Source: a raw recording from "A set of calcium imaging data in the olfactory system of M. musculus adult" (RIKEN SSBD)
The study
In vivo two-photon GCaMP imaging in adult mice of olfactory sensory neuron cell bodies, their axon terminals in glomeruli, and mitral/tufted cell dendrites and cell bodies. The collection compares activity during nasal airflow (natural breathing, artificial sniffing or continuous flow) and during odors at several dilutions.

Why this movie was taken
It is one of a series of short scans of the dorsal olfactory bulb in an anesthetized mouse, showing GCaMP3 in mitral/tufted cell dendrites in glomeruli. No odor is listed; breathing or airflow condition and sniff times are unknown. Both panels show the same 509 x 56 um strip, 0.66 um per pixel. Top (gray): fluorescence, lightly smoothed. Bottom: dF/F against the whole-movie mean, 5 um blur: black no change, red +12%, yellow +32%, white +60% or more, blue -10%, cyan -20%. There are 120 frames, 0.061 s apart (0.0 to 7.3 s). Because the reference is the movie mean, colors are not changes from a resting baseline. Detector offset is not subtracted, and motion and bleaching are uncorrected. No labels identify individual structures. The recording was not chosen for its content and may be uneventful.

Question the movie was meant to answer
Without a listed odor, does dendritic fluorescence change over time, where in the strip, and is there any rhythm?

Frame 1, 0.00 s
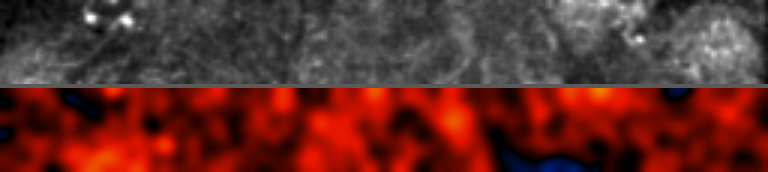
The strip crosses the glomerular layer of the olfactory bulb, where sensory axons expressing the same odorant receptor converge on a glomerulus and release glutamate onto the apical dendritic tufts of mitral and tufted cells. These cells carry GCaMP3, so their dendrites brighten when synaptic input and spikes raise calcium. Periglomerular and short-axon cells shape that response through inhibition. In other work, nasal airflow alone drives sniff-locked activity without odor, partly through mechanosensation, in most sensory glomeruli of anesthetized mice [PMC7378796]. GCaMP3 loses half its signal in about 0.13 s once calcium is removed at 37 °C [PMC4630588] and in about 0.19 s after spikes in cortical neurons [PMC3465963], so breathing at 2-4 Hz would appear as a ripple on a sustained level. The test here is whether such activity appears with no listed odor, and in which glomeruli.

A rounded, finely textured domain near one end, roughly 55 µm across, is probably a glomerulus packed with labelled tufts; the dimmer mesh elsewhere fits sparser or out-of-focus dendrites. The few very bright spots could be small cell bodies, strongly labelled processes or autofluorescent granules.

Fluorescence starts modestly above the movie mean along most of the strip, with one small region below it. The dendrites may be in a shared high-calcium phase, but later bleaching would also make the first frame look high. One frame cannot establish activity or rhythm.

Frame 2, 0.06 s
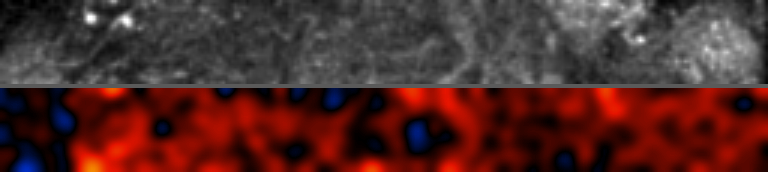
The mitral/tufted dendrites start to fall in some territories and not in others over this single 61 ms step. The end opposite the probable glomerulus drops from about 4% above the movie mean to the mean, and mid-strip tissue from about 8% to 4% above it, while the probable glomerulus hardly changes, at 5-6% above. Averaged over whole territories, drops of this size exceed photon noise, so part of the change is real.

The smaller patchwork is less trustworthy. The low region beside the probable glomerulus has recovered, and small low patches have appeared mid-strip and at the opposite end. Isolated spots that swing from about 10% above the mean to slightly below it and do not follow a glomerular outline are probably photon noise.

The unequal fall argues against bleaching alone, which should dim neighbouring tissue more evenly. Calcium clearing from some tufts before others is possible, and so is slight tissue movement. One step cannot separate these or reveal a rhythm.

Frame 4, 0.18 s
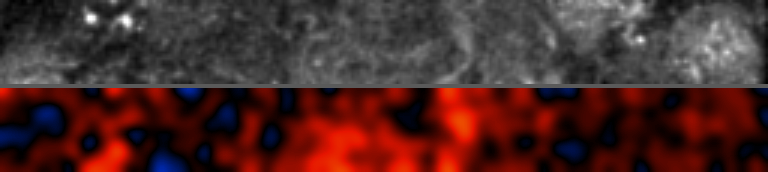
The mitral/tufted dendrites now show a dip and recovery in two separate territories, the first sign of a repeated swing. Mid-strip tissue, about 4% above the movie mean at 0.06-0.12 s, is back at 7% above by 0.18 s, and the end opposite the probable glomerulus goes from about 2% below to 2% above in the same step. The probable glomerulus does neither; it slides steadily from about 5% to 3% above the mean.

A small patch beside the opposite end is the strip's brightest point, about 26% above its mean at 0.12 s. It was already high in the first frame and has halved by 0.18 s. It need not be a dendrite sliding sideways out of the low area next to it, because the tissue is displaced laterally by less than about 0.2 µm through these frames. Movement in depth is not excluded.

Shared sensory input could raise the tufts of a mid-strip glomerulus together like this. Persistence over the next few frames would support a calcium response.

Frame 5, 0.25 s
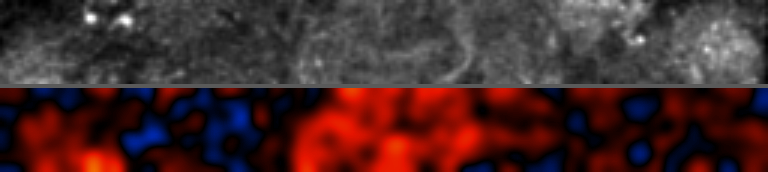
The mitral/tufted tufts mid-strip now look like one unit raising calcium together, the first credible response in this movie. The rise at 0.18 s has persisted and filled in, including much of the part that lagged, so a domain about 120 µm wide averages 8% above the movie mean, with patches at 12-17%. It ends fairly sharply, near the curved process on one side and the edge of the dendritic mesh on the other. That suits a single large glomerulus or two adjoining ones, whose tufts would share input or timing; glutamate release from sensory axons, perhaps driven by airflow, is a plausible cause.

Tissue on both sides, including the probable glomerulus at the end, stays much nearer the mean, so bleaching or a strip-wide brightness change cannot explain the pattern. Sideways movement explains so broad and uniform a gain poorly, though a focus shift remains possible. A smaller patch near the opposite end also stays high. One rise cannot show rhythm.

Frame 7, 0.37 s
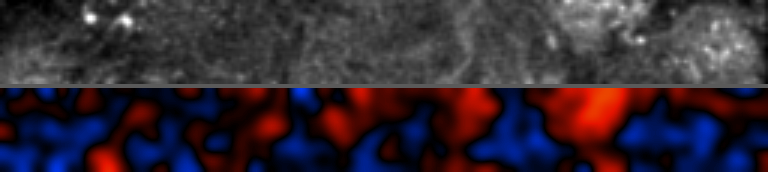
The mid-strip tufts lose their gain while a neighbouring territory brightens. Mid-strip falls from about 8% above the movie mean at 0.25 s to 5% at 0.31 s and 1% at 0.37 s. That is brisk for GCaMP3 if the movie mean is taken as the floor, but the mean is not a resting level; decay toward a lower resting level would look steeper against it. The fall therefore does not rule out the shared glomerular input suggested by the rise. The curved process fades too, as it would with either falling calcium or a focus shift.

The bright, textured domain beside the probable glomerulus, perhaps a second glomerulus cut off by the strip edge, rises instead. It climbs from about 2% above its mean at 0.25 s to 10% at 0.37 s, with patches at 15-17%, and brightens across its whole area with a rounded border while flanking tissue sits slightly below the mean. Sideways displacement is under about 0.1 µm here. A uniform gain that fills one domain suits tufts receiving the same sensory input, though focus change in depth remains a rival. The two territories peak about 0.12 s apart; no rhythm is established.

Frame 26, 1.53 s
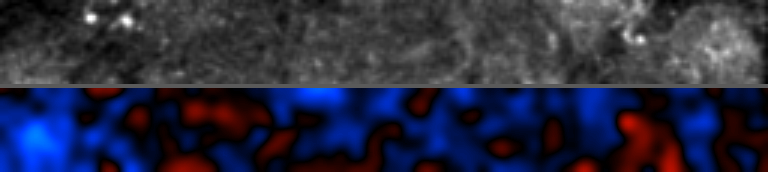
The edge-cut domain gives the clearest calcium-like transient so far. It jumps from about 3% to 13% above its mean in one frame at 1.04 s, then declines over the next 0.35 s, to about 9, 7, 5 and 2%, and is below the mean by 1.53 s. A fast rise and slower decay fit GCaMP3 in glomerular tufts, and the gain fills the domain's rounded outline while mid-strip and the opposite end fall. Together with the rise at 0.37 s and a smaller one at 0.67 s, this is good evidence for a local, repeated response in a second glomerulus.

The opposite end swings regularly, with highs at 0.61, 0.98 and 1.29 s and lows below the mean between them. Mid-strip follows nearly the same beat, and each edge-domain peak comes 0.06-0.12 s after a high at the opposite end. The spacing of about 0.35 s (2.9 Hz) is plausible for breathing, which runs at 2-4 Hz in anesthetized rodents [PMC7378796]. After 1.35 s the opposite end falls over three frames to about 7% below the mean, a pace that GCaMP3 decay toward a lower floor could produce.

Airflow-driven input would share this timing, and so would breathing movement. The probable glomerulus stays within about 3% of its mean and shows no clear beat.

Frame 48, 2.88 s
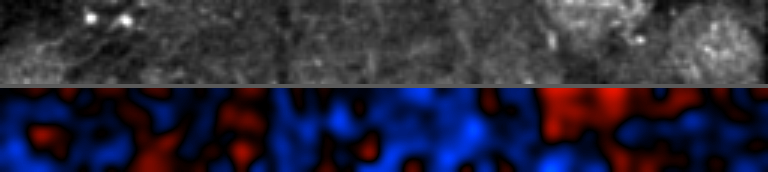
The probable glomerulus now responds as a unit, its first distinct calcium-like rise. It goes from about 1% below its mean at 1.78 s to 4-5% above at 1.84-1.90 s, holds that level until 2.08 s and is back at the mean by 2.21 s. The gain is largely confined to its outline. It begins while mid-strip and the opposite end are at a low and persists while both swing up to a high, so a shared brightness change or one movement common to the strip explains it poorly. Sensory input to its tufts is the better reading.

The other territories keep their beat of about 0.35 s. The opposite end peaks at 1.66, 2.02, 2.39 and 2.70 s with growing size, averaging about 9% at the last with patches above 20%, then falls to about 7, 1 and 2% below the mean over three frames. Thin oblique processes are clearer around that peak, as they would be with higher calcium or better focus.

The edge-cut domain rises later again, from about 1% below its mean at 2.70 s to 6-7% above at 2.76-2.88 s, as mid-strip falls below. In other work, glomeruli peak at different sniff phases, but a bulb tilting in depth could also stagger these rises.

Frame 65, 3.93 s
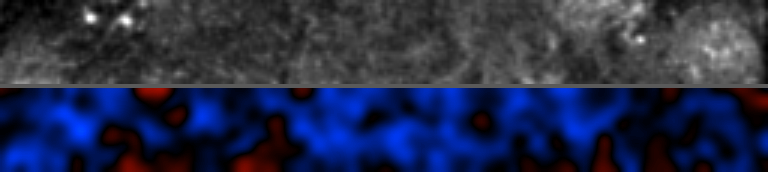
The mitral/tufted tufts of the probable glomerulus fall to their lowest level so far. They drop from the mean at 2.82 s to about 4% below it at 3.00 s and stay near 4-5% below until 3.86 s. The step is too abrupt for bleaching; withdrawal of tonic input or stronger local inhibition could do it, as could a shift in focus. Because the reference is the movie mean, this low phase may simply be nearer the resting level.

The edge-cut domain, still high at 2.88 s, sinks to about 9% below its mean at 3.37 s and then jumps to 2-5% above at 3.43-3.49 s before fading to the mean by 3.62 s. This rise again comes just after a high at the opposite end, so its tufts rejoin the rhythm after a pause.

Mid-strip tissue repeats its swing. It averages about 7% below the mean at 3.56 s, 4% above at 3.74 s, the mean at 3.80 s and 5% below at 3.93 s. The last fall takes three frames, brisk for GCaMP3 but possible above a lower floor; movement in depth remains an alternative. Low phases about 0.35 s apart fit a rhythm near 2.9 Hz, probably linked to breathing.

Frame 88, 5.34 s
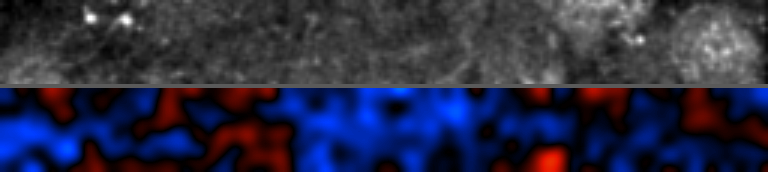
The probable glomerulus fires the movie's clearest calcium-like transient. Its tufts rise from slightly below the mean at 3.93 s to about 9% above at 4.11-4.17 s, with patches near 20%, then decline through 5% and 3% to the mean by about 4.45 s. A rise in two to three frames and a decay with a half-time near 0.12 s suit GCaMP3. The gain fills the glomerular outline without a change in the relative sharpness of its fine texture, and it outlasts the lows of mid-strip and the opposite end at 4.23-4.29 s, which argues against movement through focus. A smaller repeat reaches about 5% at 4.84 s. With no odor listed, airflow or spontaneous sensory input could drive it.

The edge-cut domain rises at 4.17 s and again at 5.21 s, to about 8%, each time one frame after a high at the opposite end. Mid-strip is low at 4.97 s, high at 5.09-5.15 s and about 5% below the mean at 5.34 s, keeping the breathing-range rhythm.

The territory between mid-strip and the opposite end stands about 5-6% above the mean from 5.15 to 5.28 s, with a sharp border against mid-strip at the end of that period, which suits a separate glomerulus. It then loses almost all of that gain within one frame, faster than GCaMP3 should allow, so for this event movement or another cause remains possible.

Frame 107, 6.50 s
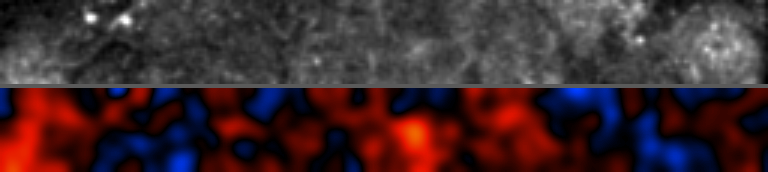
The mitral/tufted dendrites keep a cycle of about 0.35 s (2.9 Hz), strongest at the end opposite the probable glomerulus. That territory peaks at 5.46, 5.82, 6.19 and 6.50 s, averaging 7-9% above the movie mean. Mid-strip reaches its highs at or one frame before these, at 6.13 and 6.44 s, about 4% above, with a low of 2% below between them. The steady order suggests two territories driven at slightly different sniff phases, though a bulb tilting in depth could also stagger them.

The edge-cut domain runs behind both. It peaks at 5.52 and 5.88 s, up to about 6% above its mean, one frame after the opposite end, and is low as mid-strip rises. Its next peak barely reaches the mean, and by 6.38-6.44 s it is about 6-7% below, so its response varies from cycle to cycle.

A small mid-strip patch, about 15-20 µm across, rises with each of several cycles. It stays above the mean at 6.32 s, when its surroundings are low, and reaches about 15-20% above at 6.50 s. Calcium lingering in a tuft or cell body could do this, or a brighter structure may have drifted into focus. The probable glomerulus drifts slowly within about 3% of its mean, without a distinct transient.

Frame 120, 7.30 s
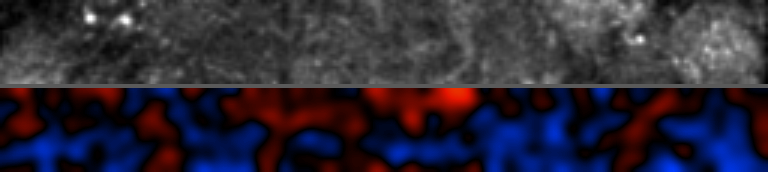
The mitral/tufted dendrites end the movie with the same rhythm, and the probable glomerulus adds one more small transient. Its tufts, about 2-4% below the mean at 6.63-6.80 s, rise within one frame to 4% above at 6.93 s, then decay through 3% to just above the mean by 7.05 s. They hold there while mid-strip rises, and dip below only in the last frame. This brief local rise resembles its earlier ones and needs no see-saw with mid-strip.

Mid-strip is low at 7.05 s, climbs to about 7% above the movie mean by 7.18 s, with patches near 20%, and is close to the mean by 7.30 s. The curved process is clearest during that rise, which fits either higher calcium in its dendrite or better focus. The opposite end rises slightly later, still low at 7.12 s and above the mean by 7.18-7.24 s. The edge-cut domain stays below its mean, dipping furthest, to 7% below, as mid-strip peaks. The small patch seen at 6.50 s no longer stands out from its surroundings.

Overall, fluorescence oscillates near 2.9 Hz in three territories, at fixed relative phases, while the probable glomerulus gives irregular transients. Calcium driven by airflow or ongoing sensory input is the better overall explanation; movement in depth may contribute and is not excluded.

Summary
In a glomerulus, sensory axons sharing one odorant receptor excite mitral and tufted cell dendrites, and local inhibition shapes the response. GCaMP3 reports the resulting dendritic calcium and loses half its signal in roughly 0.13-0.19 s in other work [PMC4630588, PMC3465963].

The dendrites here are active in separate, glomerulus-like territories. The probable glomerulus brightens as a unit at 1.84-2.08 s, at 4.11-4.35 s (about 9% above the movie mean, patches near 20%), and more weakly at 4.84 and 6.93 s. The edge-cut domain beside it has transients at 0.37, 1.04 (about 13%), 2.76-2.88, 3.49, 5.21 and 5.88 s. Several of these rise within one to three frames and decay more slowly, and they fill one domain while neighbours fall, as tuft calcium should. Mid-strip and the end opposite the probable glomerulus swing repeatedly instead, by about 5-10% either side of the mean. Sideways displacement stays below about 0.3 µm, so lateral movement is a poor explanation; movement in depth cannot be measured here.

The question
Yes: fluorescence changes over time without a listed odor. The rhythmic changes are strongest at the opposite end, then mid-strip, then the edge-cut domain; the probable glomerulus changes in irregular transients.

The rhythm is clear. Twenty cycles at the opposite end average 0.35 s (2.9 Hz), within the 2-4 Hz breathing range of anesthetized rodents [PMC7378796]. It is confined mainly to three territories with sharp borders and is weak between them. Airflow-driven calcium explains this best, and in other work most sensory glomeruli of anesthetized mice lock to sniffs without odor [PMC7378796]. No respiration trace or calcium-insensitive signal proves it, and the reference is the movie mean, so resting activity cannot be judged.

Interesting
1. The territories keep a fixed order. Mid-strip leads the opposite end by about 30 ms, and the edge-cut domain follows the opposite end by about 70 ms, in both halves of the movie. They could be glomeruli with different sniff phases, or tissue at depths that enter focus in turn. Confidence in the order is high; in a neural cause, moderate. A calcium-insensitive red label and a respiration trace would separate these.

2. The cycles at the opposite end ride on a slower change: lows dominate at about 0.4-2.2 s, while highs strengthen near 2.4-2.8 s and 4.7-6.5 s. Slow drift, blood-volume change or varying airflow drive could do this; simple bleaching would not. Confidence is moderate for the change, low for its cause. Longer, motion-corrected recordings with controlled airflow would test it.

3. The edge-cut domain brightens strongly in some cycles and hardly in others, usually one frame after a high at the opposite end, while the probable glomerulus gives sparse transients without a steady phase. Cycle-to-cycle gating by inhibition or weak sensory drive is possible. Not every event fits calcium: the territory between mid-strip and the opposite end, high at 5.15-5.28 s, drops back within one frame, faster than GCaMP3 should allow. Blocking nasal flow while breathing continues through a tracheal tube should abolish a sensory response and leave movement.

